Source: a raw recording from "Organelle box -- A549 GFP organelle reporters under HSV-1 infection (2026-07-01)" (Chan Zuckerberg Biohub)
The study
Live A549 human lung adenocarcinoma cells, each well carrying one GFP-tagged organelle marker, are left uninfected or infected with mCherry-tagged herpes simplex virus 1 (HSV-1) at MOI 3 and imaged on a spinning-disk confocal.

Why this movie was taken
It is one of 16 fields from infected well B2 with the chromatin marker; 9 fields from well A2 are uninfected controls. The collection surveys organelle markers with and without virus; this field was not chosen for what it shows. Four panels show the same field: top left, GFP-tagged H2BC21 (chromatin), a maximum projection that may not span the whole cell depth; top right, label-free phase reconstructed from brightfield, one plane; bottom left, viral mCherry, which reports infected cells, one plane; bottom right, Hoechst (DNA), one plane. Seven frames, at 0, 3, 6, 9, 12, 15 and 18 h after virus was added; 0.351 µm per pixel. Fluorescence has fixed contrast and gamma 0.7, and the brightest parts can saturate. Bleaching, drift and focus are uncorrected. Cells can move, divide or detach unseen between frames, and fields of one well may overlap.

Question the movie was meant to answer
Do the chromatin marker, DNA stain, cell shape and viral mCherry signal change over 18 h after virus is added, and if so when and in which cells?

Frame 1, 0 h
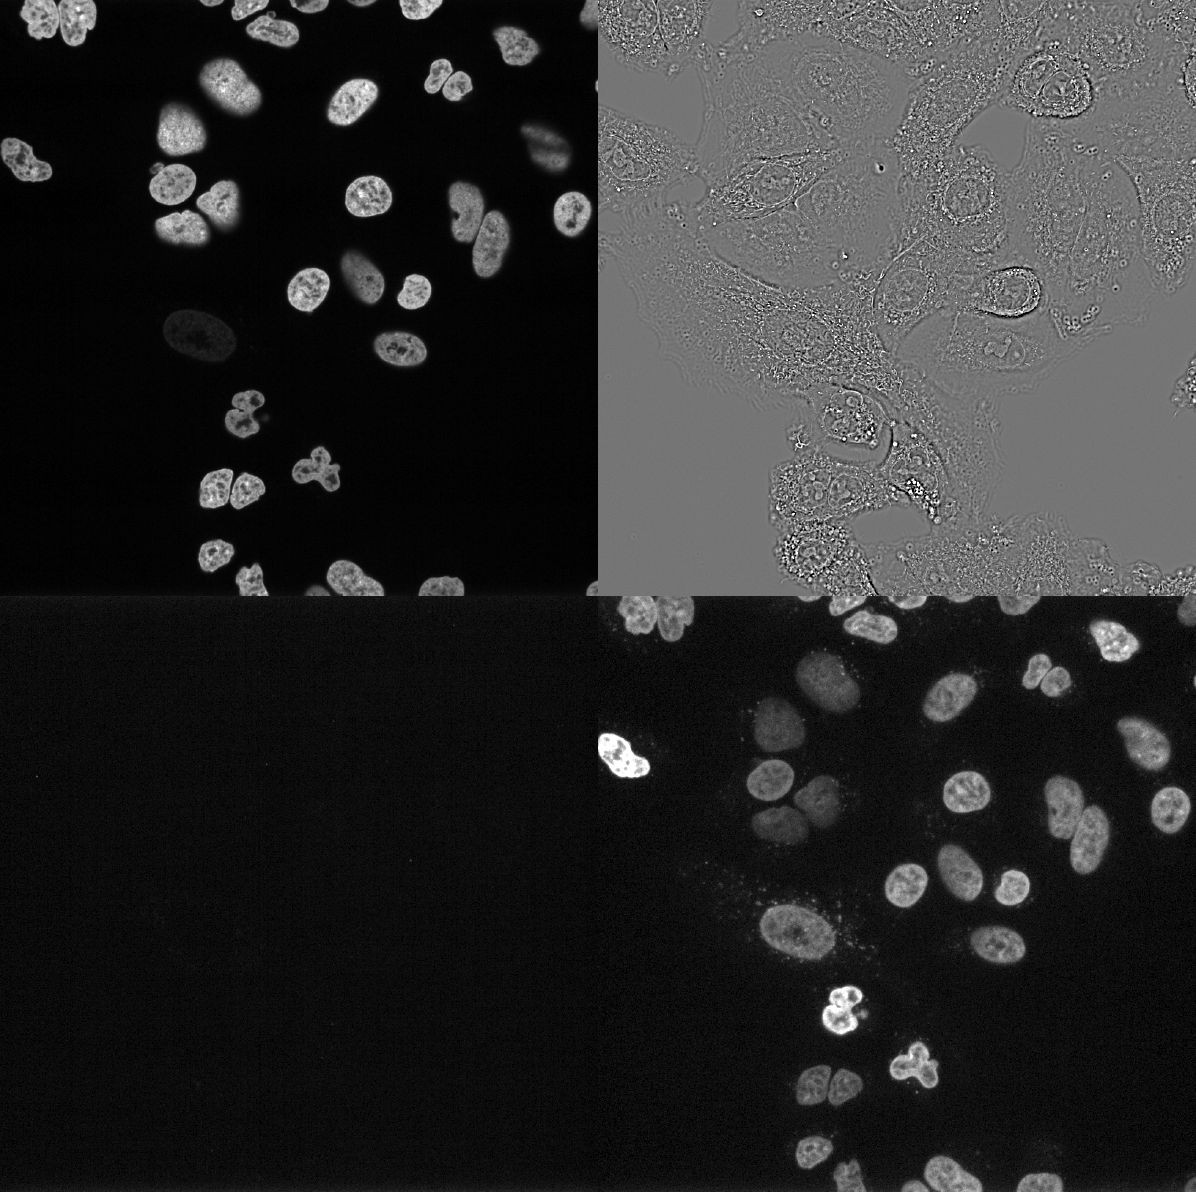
These A549 lung adenocarcinoma cells are in the state HSV-1 will have to remodel: interphase, with chromatin filling each nucleus. GFP-H2BC21, a core histone, and Hoechst both outline that chromatin, and the dark holes in it are probably mostly nucleoli. In other work, HSV-1 capsids dock at nuclear pores and release their DNA into the nucleus. Viral genes are then expressed in a cascade, and growing replication compartments push host chromatin toward the nuclear rim. The movie asks whether and when such changes accompany viral mCherry; at MOI 3, most cells would be expected to receive virus.

No cell yet shows mCherry above background, as expected before viral genes have had time to be expressed, though entry itself could go unseen. Most cells are flat and spread with broad thin margins, while a few are compact with sharp, high-contrast edges and small nuclei. The population already varies before any viral effect: several nuclei are lobed or paired, and a few take up Hoechst very strongly. One large nucleus carries little H2B-GFP despite clear Hoechst, so it probably expresses the tag weakly rather than lacking chromatin; Hoechst-positive specks around it are of unknown origin. I see no mitotic figures. These differences are the baseline, so odd shape or brightness alone cannot later be credited to infection.

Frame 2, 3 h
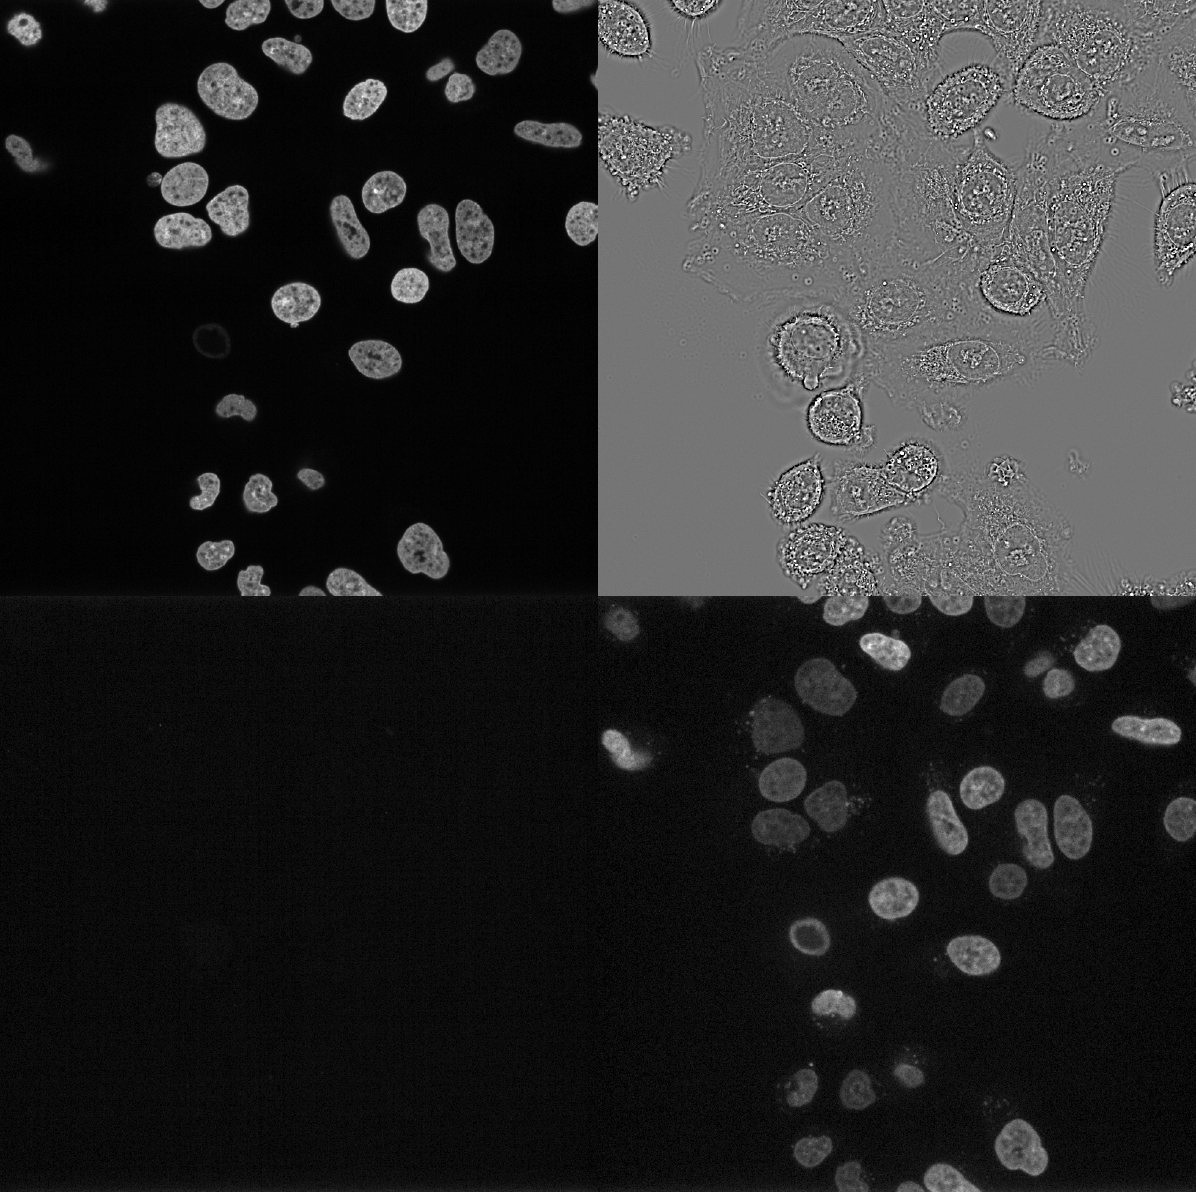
The first strong change is in one cell: the large, weakly tagged nucleus has shrunk from about 28 by 18 µm to 15 by 13 µm, with its chromatin drawn into a rim around a dark centre in both Hoechst and H2B-GFP. Its broad cell body has rounded up. This fits HSV-1 pushing host chromatin to the nuclear rim, and in Vero cells replication compartments coalesce and displace chromatin from about 4 h (PMC6832731). The shrinkage fits less well: nuclear volume there stayed near normal at 4 and 8 h and rose only by 12 h. Rounding of the cell, or ring-shaped condensation in early death, is therefore a real alternative. Its mCherry is a haze only just above that of other cells, so the reporter does not settle it.

Neighbouring cells toward the bottom have also retracted and rounded, opening bare gaps, which suggests weakened adhesion from infection, stress or ordinary motility. Most other cells stay spread with chromatin throughout their nuclei and no clear mCherry. The sharper GFP texture in some is probably focus. Hoechst has dimmed across the field, by nearly half in the typical nucleus; it also falls in uninfected wells, so much of the loss is probably not viral.

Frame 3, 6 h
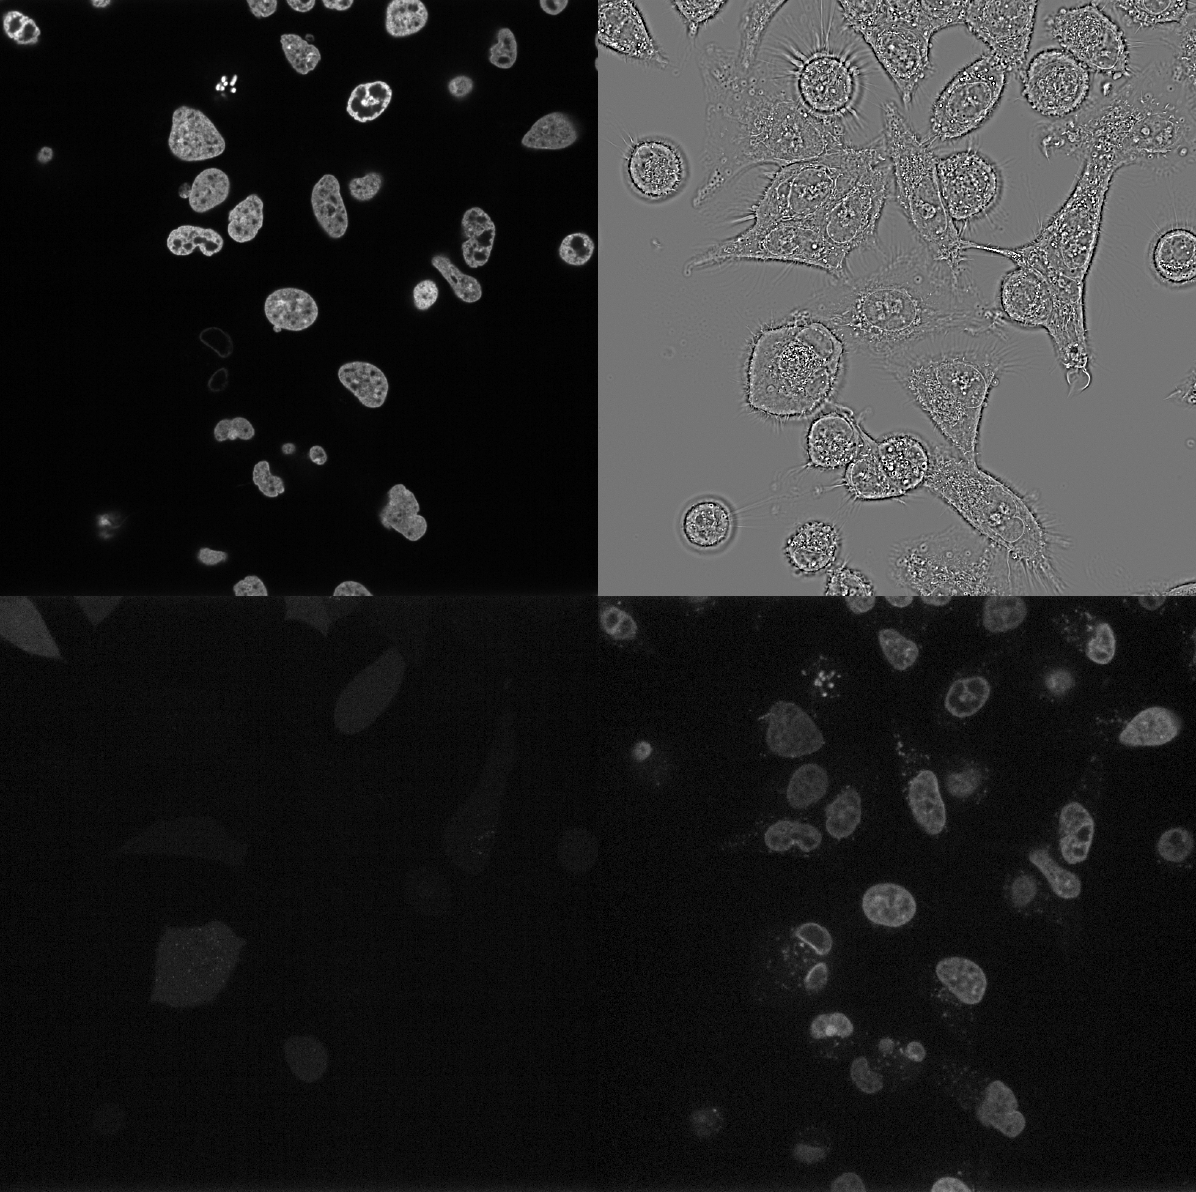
Infection has now become visible: several cells carry faint mCherry throughout the cell body, and in many of them the nucleus is being reorganised. In the mCherry-positive cells near the top and right, and in one bean-shaped nucleus of the spread cluster, H2B-GFP that filled the nucleus at 3 h, or did so with only small holes, now surrounds large chromatin-free spaces that Hoechst also lacks. These are probably growing replication compartments displacing host chromatin, though no viral marker labels them directly. Cells without clear mCherry mostly keep filled nuclei, so infection is progressing unevenly. The match is imperfect: one small, compact nucleus with faint mCherry has no large holes.

The weakly tagged cell is now mCherry-positive and larger, with two thin chromatin rings. That favours a viral origin over the early death I considered; the second ring could be a lobe or a neighbour's nucleus.

The sheet has pulled apart into rounded and spindle cells, including mCherry-negative ones. One mCherry-negative cell, probably the uppermost of the spread cluster, has rounded on radiating retraction fibres with its chromatin in bright, compact clumps. Such rounding is typical of mitosis, so this could be a cell in mitosis, perhaps a faulty one, or early apoptosis.

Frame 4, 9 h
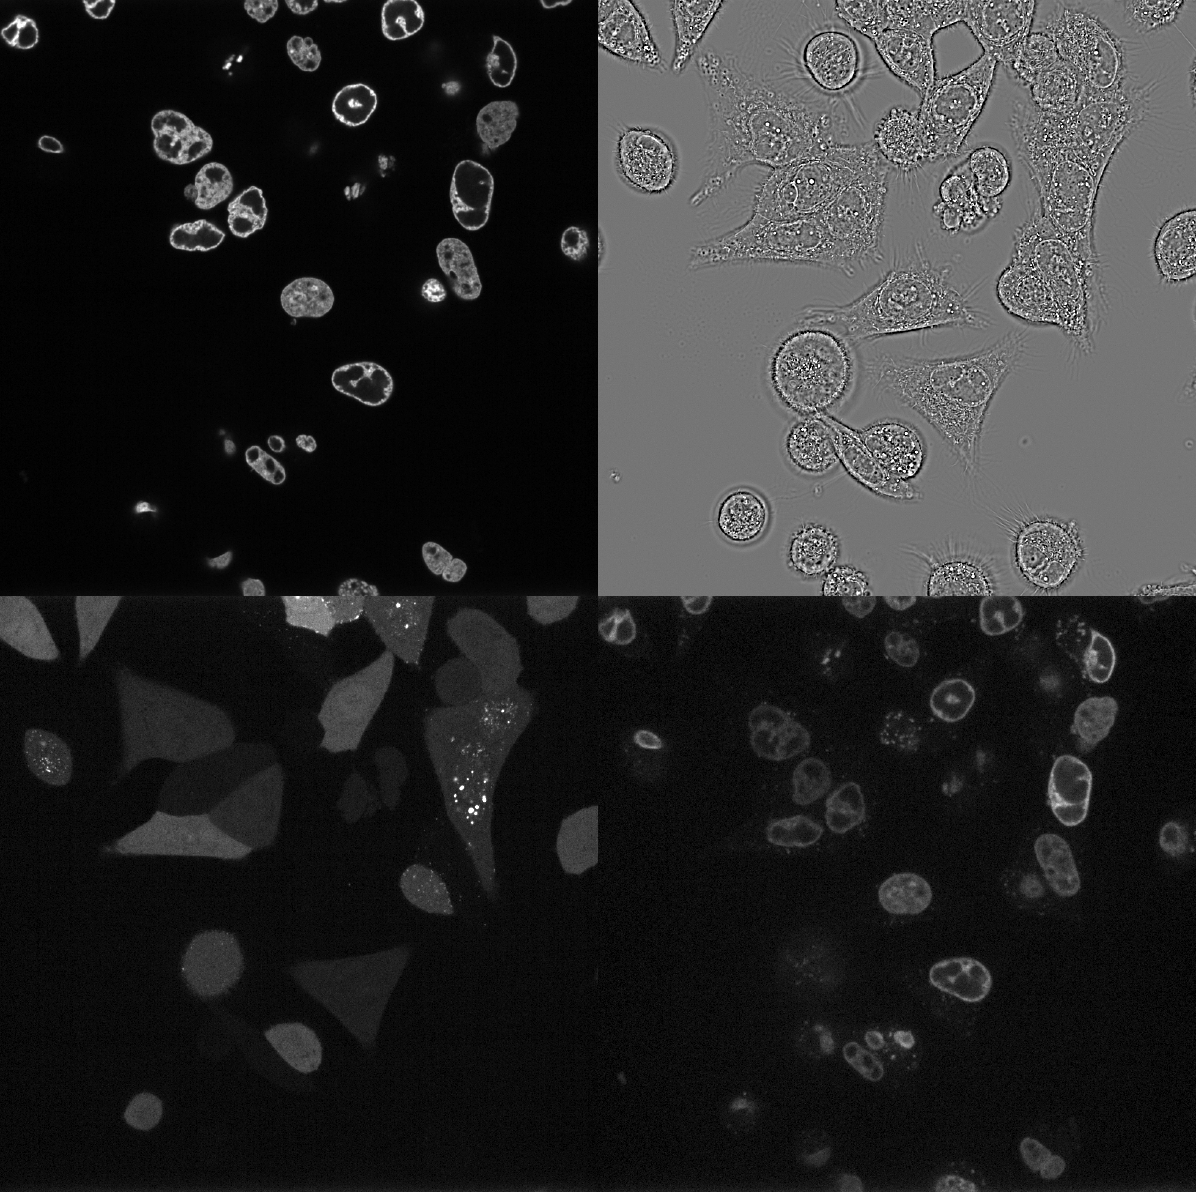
Infection has moved from a few cells to most of the field, with roughly two thirds of nuclei now in mCherry-positive cells, and nuclear remodelling largely follows it. Viral mCherry has brightened sharply, consistent with accelerating viral gene expression, but levels differ widely, so cells are probably at different stages. In the spread cluster of four, all now mCherry-positive, chromatin has opened into holes, least in the faintest cell. The triangular cell below has only faint mCherry, yet its filled nucleus has become a thin chromatin rim with a few inward strands and has enlarged by about a quarter, so reorganisation does not scale simply with reporter brightness. Its mCherry-negative neighbour keeps a filled nucleus. The nucleus of the puncta-rich cell has grown by about half around a large chromatin-poor space, strengthening the replication-compartment reading.

The bright mCherry puncta could be viral assemblies or vesicles.

The weakly tagged cell has rounded, and its nuclear rings are no longer resolved, perhaps out of focus. Another cell with faint mCherry has split into blebbing lobes, with two separate masses of condensed chromatin in the two main ones. That resembles a faulty division at least as much as apoptosis. The round cell with clumped chromatin persists intact, so it has not broken up as a dying cell might. A lobed-nucleus cell without clear mCherry also rounded, so rounding alone does not mark infection.

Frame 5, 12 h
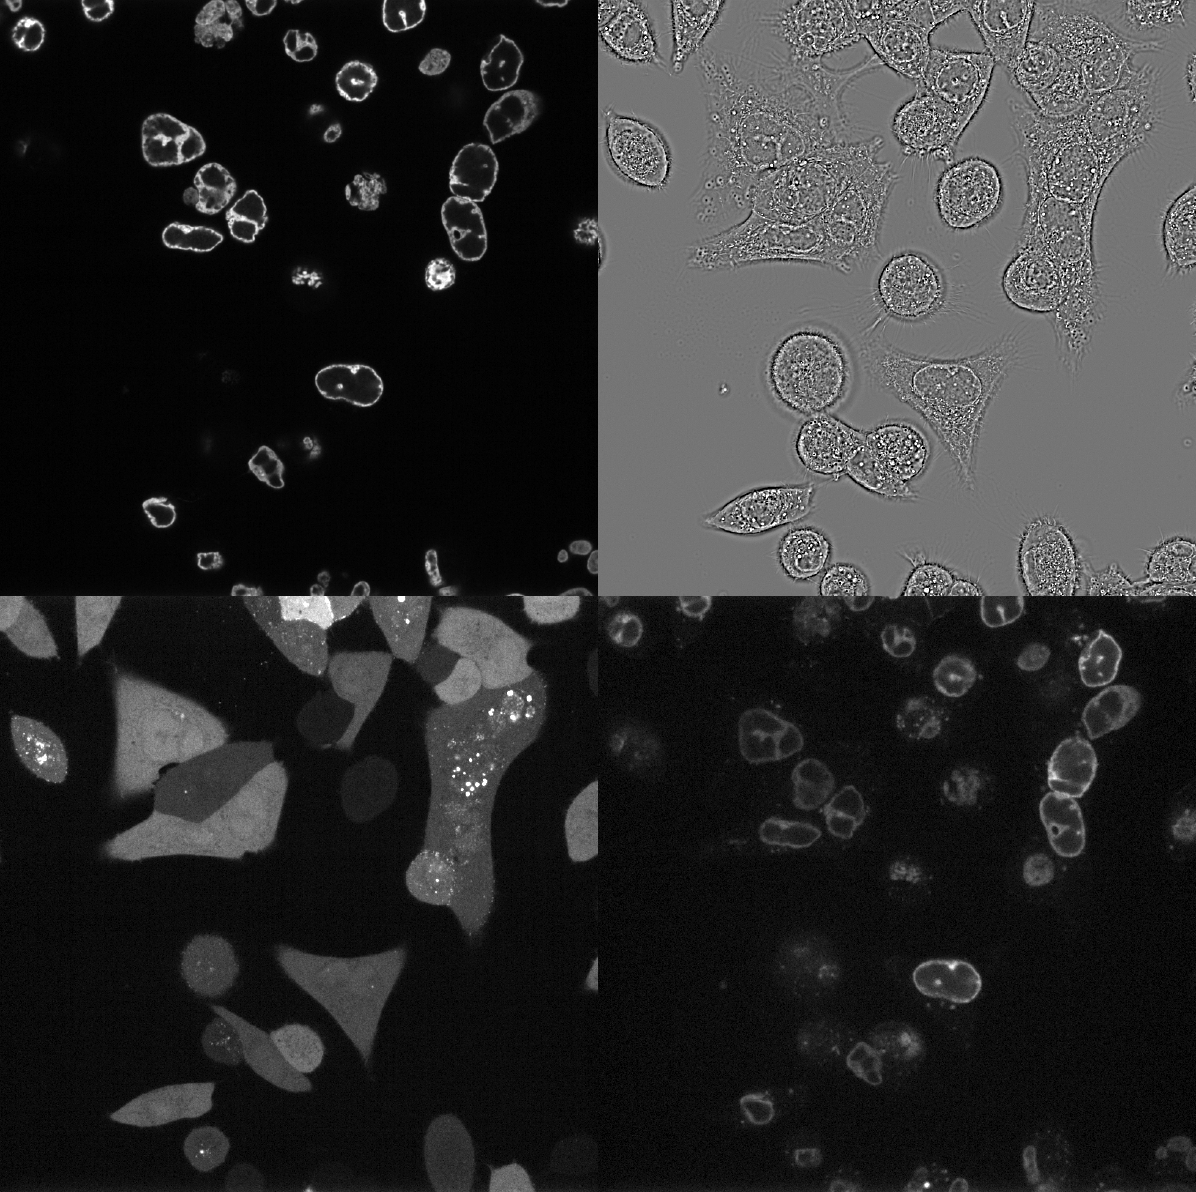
Infection is advancing within each cell and seems to be joining at least one neighbour. The puncta-rich cell has broadened around a neighbouring nucleus that was outside its mCherry-positive area at 9 h. That nucleus has gone from filled to rim-like, and one even cytoplasmic level now runs past it. Cytoplasmic mixing through fusion, as HSV-1 glycoproteins can cause, would explain this; overlapping cells remain possible. The round cell at its lower side stays brighter, so it has probably not joined. In the cluster of four, two cells that differed more than twofold in mCherry at 9 h now match with no visible step. Their nuclei remain separate and either cell could simply have caught up, so matching alone does not show fusion.

The triangular cell brightened only after its chromatin had reached the rim, so there remodelling preceded strong reporter signal. The cluster's dimmest cell still lags.

The mCherry-negative cell above the triangular one has rounded, its chromatin clumped: mitosis or early death. The cell that was blebbing at 9 h appears to be one smooth oval again, with a single mass of many small chromatin lobes. A failed division that left a multilobed nucleus would explain this better than apoptosis. A similar many-lobed nucleus has appeared at the upper edge, possibly the clumped round cell, which has left its earlier place.

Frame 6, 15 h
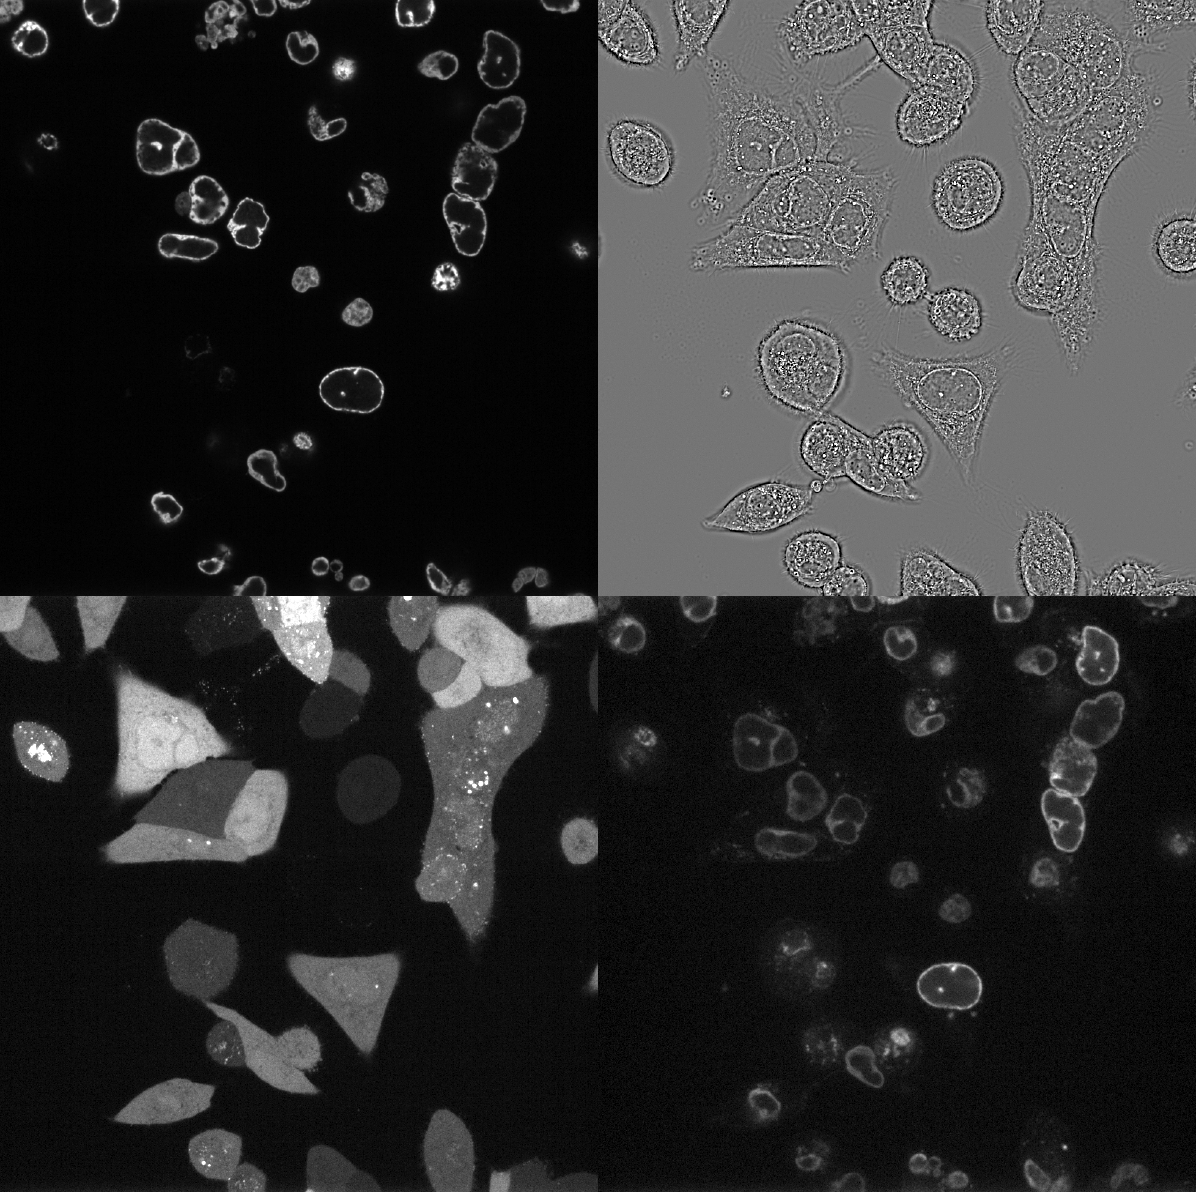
Infection keeps advancing, yet one cell has divided beside it. The mCherry-negative rounded cell above the triangular one is replaced by two smaller round cells, still joined by a thin bridge. Each has a compact, filled nucleus and no clear diffuse mCherry, so its clumped chromatin at 12 h was mitotic rather than dying.

In the cluster of four, a sharp mCherry step again separates the two cells that matched at 12 h, so they remain separate cells. Fusion remains plausible for the puncta-rich body, where one even level still surrounds three nuclei. The round cell at its lower side is still brighter and edged by puncta, so it is probably separate. The middle nucleus of that body has lost its smooth chromatin rim and turned grainy over its upper half, suggesting further breakdown of chromatin order. Below, a spindle cell has brightened to the level of its round neighbour; mixing could do this, but so could independent expression.

The cluster's dimmest cell has now opened a large chromatin-free space while its mCherry stays low, again separating remodelling from reporter brightness. The triangular cell's nucleus is now about half again as large as at 6 h, with little chromatin inside. In the brightest cluster cell mCherry is about 1.2 times higher over the nucleus than beside it, much as at 12 h, and in the triangular one slightly less, so any nuclear accumulation is modest and cell thickness could contribute.

